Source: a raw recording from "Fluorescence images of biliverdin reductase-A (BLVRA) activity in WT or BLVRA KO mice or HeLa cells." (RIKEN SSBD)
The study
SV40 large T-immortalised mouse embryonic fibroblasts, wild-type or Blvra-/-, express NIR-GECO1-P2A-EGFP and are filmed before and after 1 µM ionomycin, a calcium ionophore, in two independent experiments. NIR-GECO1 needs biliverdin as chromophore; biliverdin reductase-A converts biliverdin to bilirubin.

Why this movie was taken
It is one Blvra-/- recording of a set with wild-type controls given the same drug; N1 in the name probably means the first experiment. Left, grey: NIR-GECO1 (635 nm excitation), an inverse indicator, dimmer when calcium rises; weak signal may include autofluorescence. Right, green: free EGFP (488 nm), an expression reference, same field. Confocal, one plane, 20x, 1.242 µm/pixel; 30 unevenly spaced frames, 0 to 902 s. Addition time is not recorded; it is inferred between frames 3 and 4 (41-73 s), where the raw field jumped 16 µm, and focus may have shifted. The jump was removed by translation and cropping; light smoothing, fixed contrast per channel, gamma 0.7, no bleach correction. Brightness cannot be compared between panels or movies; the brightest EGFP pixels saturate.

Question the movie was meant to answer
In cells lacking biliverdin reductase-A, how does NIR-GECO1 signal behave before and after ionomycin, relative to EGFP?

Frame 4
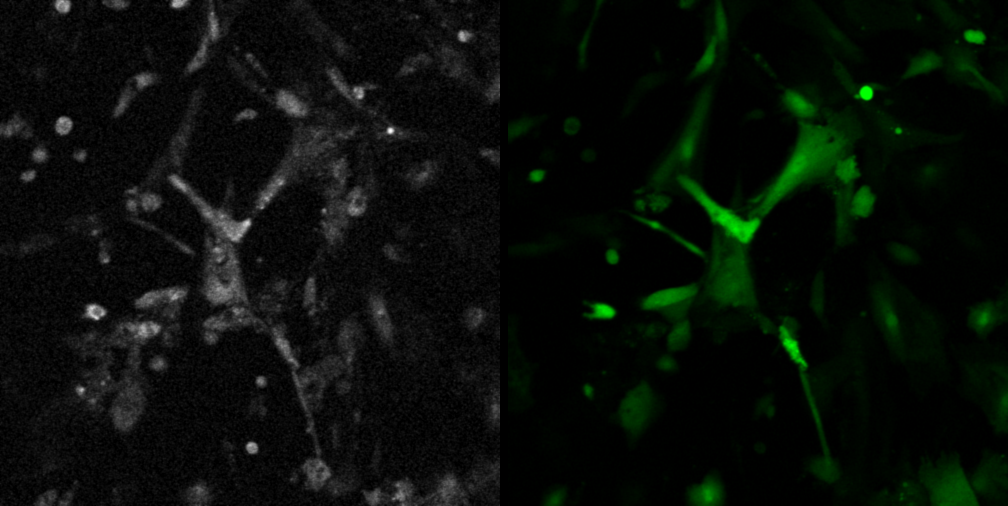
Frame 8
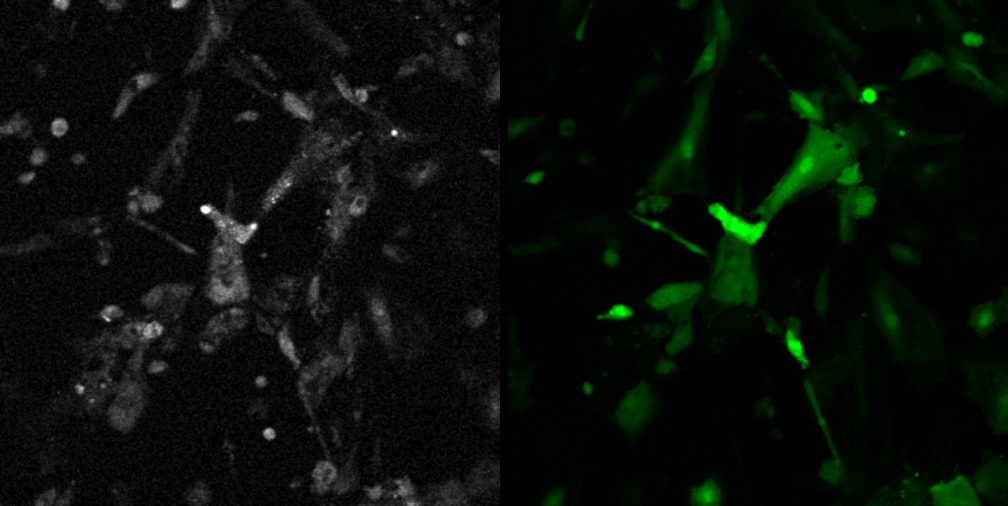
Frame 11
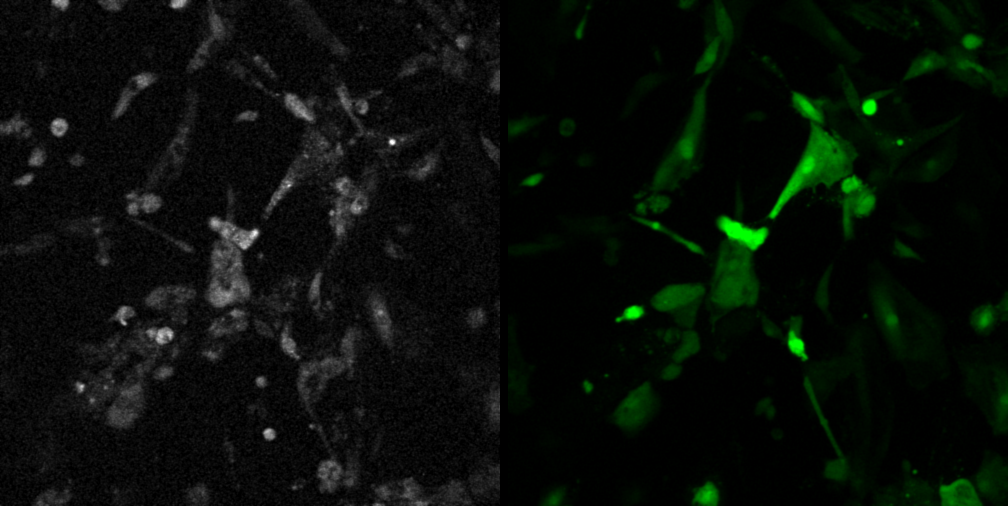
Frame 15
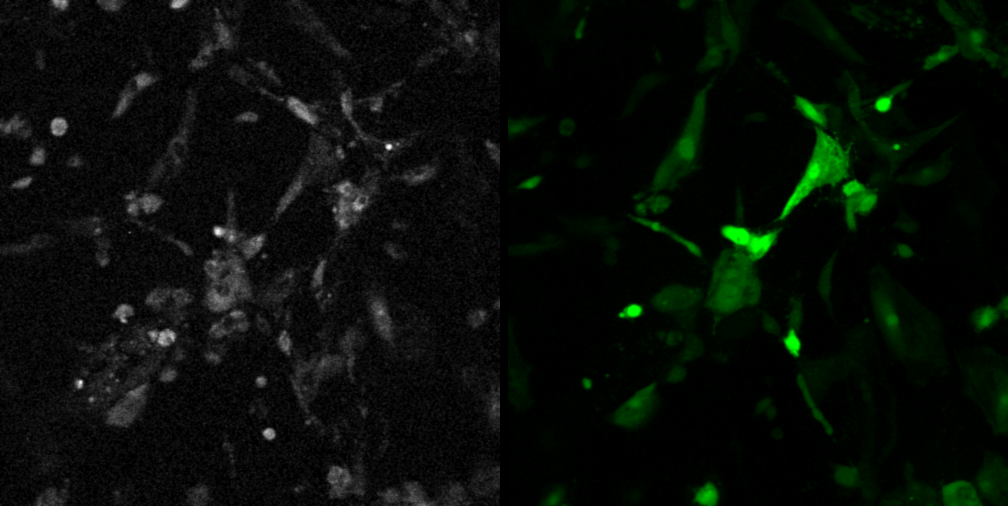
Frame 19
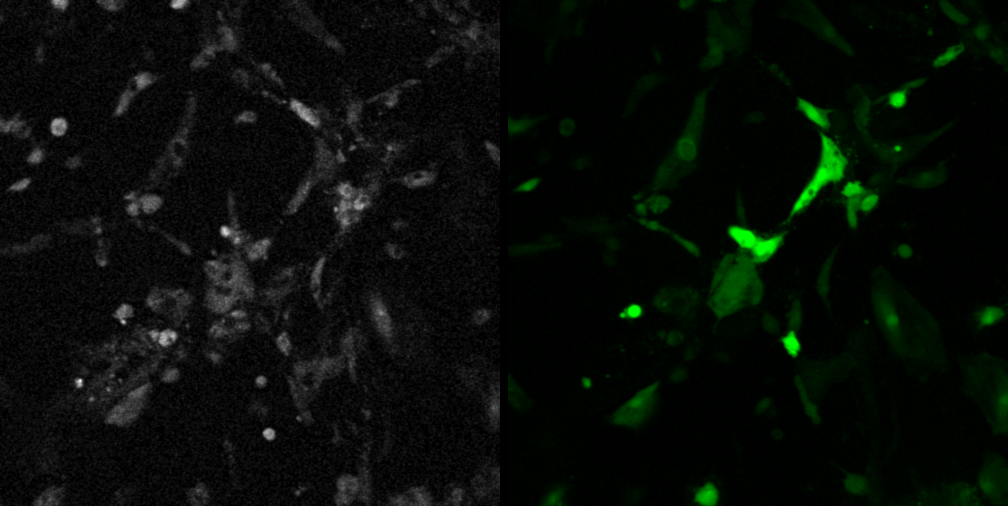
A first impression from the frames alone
Cells with the largest sensor drop keep EGFP longest, while weak responders leak early. Seen: the V, broad cell and spindle body lose about 60% or more of NIR-GECO1 signal at the drop. The V and broad cell lose EGFP clearly only after about 684 s, and the spindle body hardly at all. The square and lens-shaped cells lose only about a fifth at the drop, yet empty earlier: the lens cell by about 435 s, the square cell from 622 to 809 s. If calcium overload alone set membrane failure, the strongest responders should fail first. Inference: weak responders may already have been calcium-loaded or fragile, so a small drop would mark poor health. Alternatively, thin, dim cells may simply empty faster because of their surface-to-volume ratio, and saturation may hide early loss in bright cells. Only a few cells are compared.

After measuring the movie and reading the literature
Weak first responders leak somewhat more often
After a calcium-raising drug, fibroblasts whose sensor dimmed little lost their green protein somewhat more often (28 of 73) than those that dimmed strongly (16 of 75), but the link is weak, fails in one movie and under most tests, and its cause is untested.

The first reader's rule is not dependable: tests on the continuous size of the drop came out null, and the cause cannot be tested here, with no calibrated baseline calcium or membrane dye. A weak tendency in the proposed direction remains.

Ionomycin raises calcium, so the inverse sensor dims; later some cells lose free EGFP, probably by leakage (inferred). In the named cells, the V, broad and spindle cells dimmed by 67-68% and the square cell by 20%. The V reached half EGFP at 902 s, the square at 737 s, while the broad cell ended at 0.53 and the spindle at 0.93. The lens-shaped cell was misread: it dimmed by two thirds, one frame late, with EGFP intact, and then emptied by 388 s. A strong responder therefore leaked early.

Across 31 tracked cells in this movie, 9 of 15 weak and 6 of 16 strong responders lost more than half their EGFP (p=0.29); rank correlation was 0.05. Across five movies, 28 of 73 weak and 16 of 75 strong responders did so (stratified p=0.010). Removing the six named cells left p=0.015. Three of the four other movies lean this way, none significantly; WT2 reverses (8/9 strong, 6/8 weak). Changing the loss cut-off gave p=0.07-0.08. A continuous logistic test gave p=0.23, or 0.43 after expression, NIR brightness and area. Brighter cells, chosen post hoc, showed a clearer split (8/46 strong, 18/45 weak, p=0.008), but their pooled correlation was only about 0.2-0.25 and not significant after adjustment. No p value is corrected for the many analyses.

The drop is an imperfect measure of calcium. EGFP-poor pixels fell about 30%, the brightest 68%, and the lens cell kept about 30% of NIR after losing EGFP. A floor of autofluorescence or bound material is a likely diluter (inferred), but does not fully explain the square cell.

Processing could contribute. Fixed display contrast clips EGFP, notably in the V; one optical plane confuses contraction, thickness and focus; cropping excluded edge cells; two-dimensional masks mix neighbours. Dividing by EGFP did not change the counts, so a shared focus shift is not the main cause. Drop values depended on mask choice.

The source paper, PMC10511041, reports a roughly 50% early decrease in both genotypes; the text I read does not discuss EGFP loss. The nearest opened single-cell timing work, PMC8167089, concerns ferroptosis. What is left as new is a weak, unproven association. Whether weak responders were calcium-loaded, fragile or simply thin remains open.

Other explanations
1. Weak responders are pre-loaded or fragile: about 12%. For: 28/73 v 16/75; bright cells 18/45 v 8/46, p=0.008. Against: lens; WT2; adjusted tests null; cannot be tested here without calibrated calcium and a viability dye. 2. Thin, dim or small cells empty faster: about 20% as contributor. For: area trend in the main movie (rho 0.31-0.33, p 0.07-0.09), and adjustment weakens the association. Against: no area effect in KO2, KO3, WT2. 3. Non-sensor NIR floor mimics weak response: about 35% as contributor; evidence above. Against: the tendency is present among brighter cells, where the floor matters less. 4. Saturation delays apparent loss in bright cells: real for the V; cannot explain the spindle's 0.93. 5. Focus shift at addition: small in named cells (EGFP -4 to -13%); dividing by EGFP leaves 16/75 v 28/73 unchanged. 6. EGFP bleaching as main cause of loss: unlikely, as neighbours keep about 0.9-1.2 under the same light. 7. Neighbour overlap or segmentation error: possible; the drop of the upper-left cell ranges from 13% (tracked) through 33% (static) to 47% (core) by mask.

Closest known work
Nearest opened: PMC10511041: same cells, drug and sensor; early drop only, no late EGFP loss. PMC8167089 (passages): single-cell t50 lags between calcium rise and propidium iodide entry in NIH-3T3 ferroptosis; differs in trigger, and the passages read do not relate calcium amplitude to rupture time. PMC7723245 (passages): NIR-GECO2 and ionomycin in HeLa, no leakage in passages read. PMC10380776 not opened (abstract opening): calcium overload and NINJ1 in acinar rupture. Left as new: only the weak association between early sensor drop and later EGFP loss, unproven.

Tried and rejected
Several analyses were run, so all p values are uncorrected and the median-split tests are post hoc. Static territories disagreed: KO3 positive (rho 0.33, p=0.03; partial 0.38, p=0.012), WT2 negative (-0.48, p=0.03), main null; cells contract out of them. Tracked-mask drops let masks grow in dim cells: they lowered drops (upper-left 13%), gave KO3 rho -0.37 (p=0.03) and WT2 drop-t50 -0.50 (p=0.04), and inflated drop-EGFP rho (0.39-0.84); I replaced drop, but not EGFP loss, by static masks. Results for the reader: WT3 EGFP-corrected drop v t50 rho 0.52, p=0.01; main bright cells, absolute drop per EGFP v kept, 0.48, p=0.04, and WT3 bright drop-t50 0.56, p=0.02; pooled bright t50 r=0.25, p=0.015-0.019, adjusted p about 0.10. My first draft called this not real; the counts did not justify that. Script error: a check.

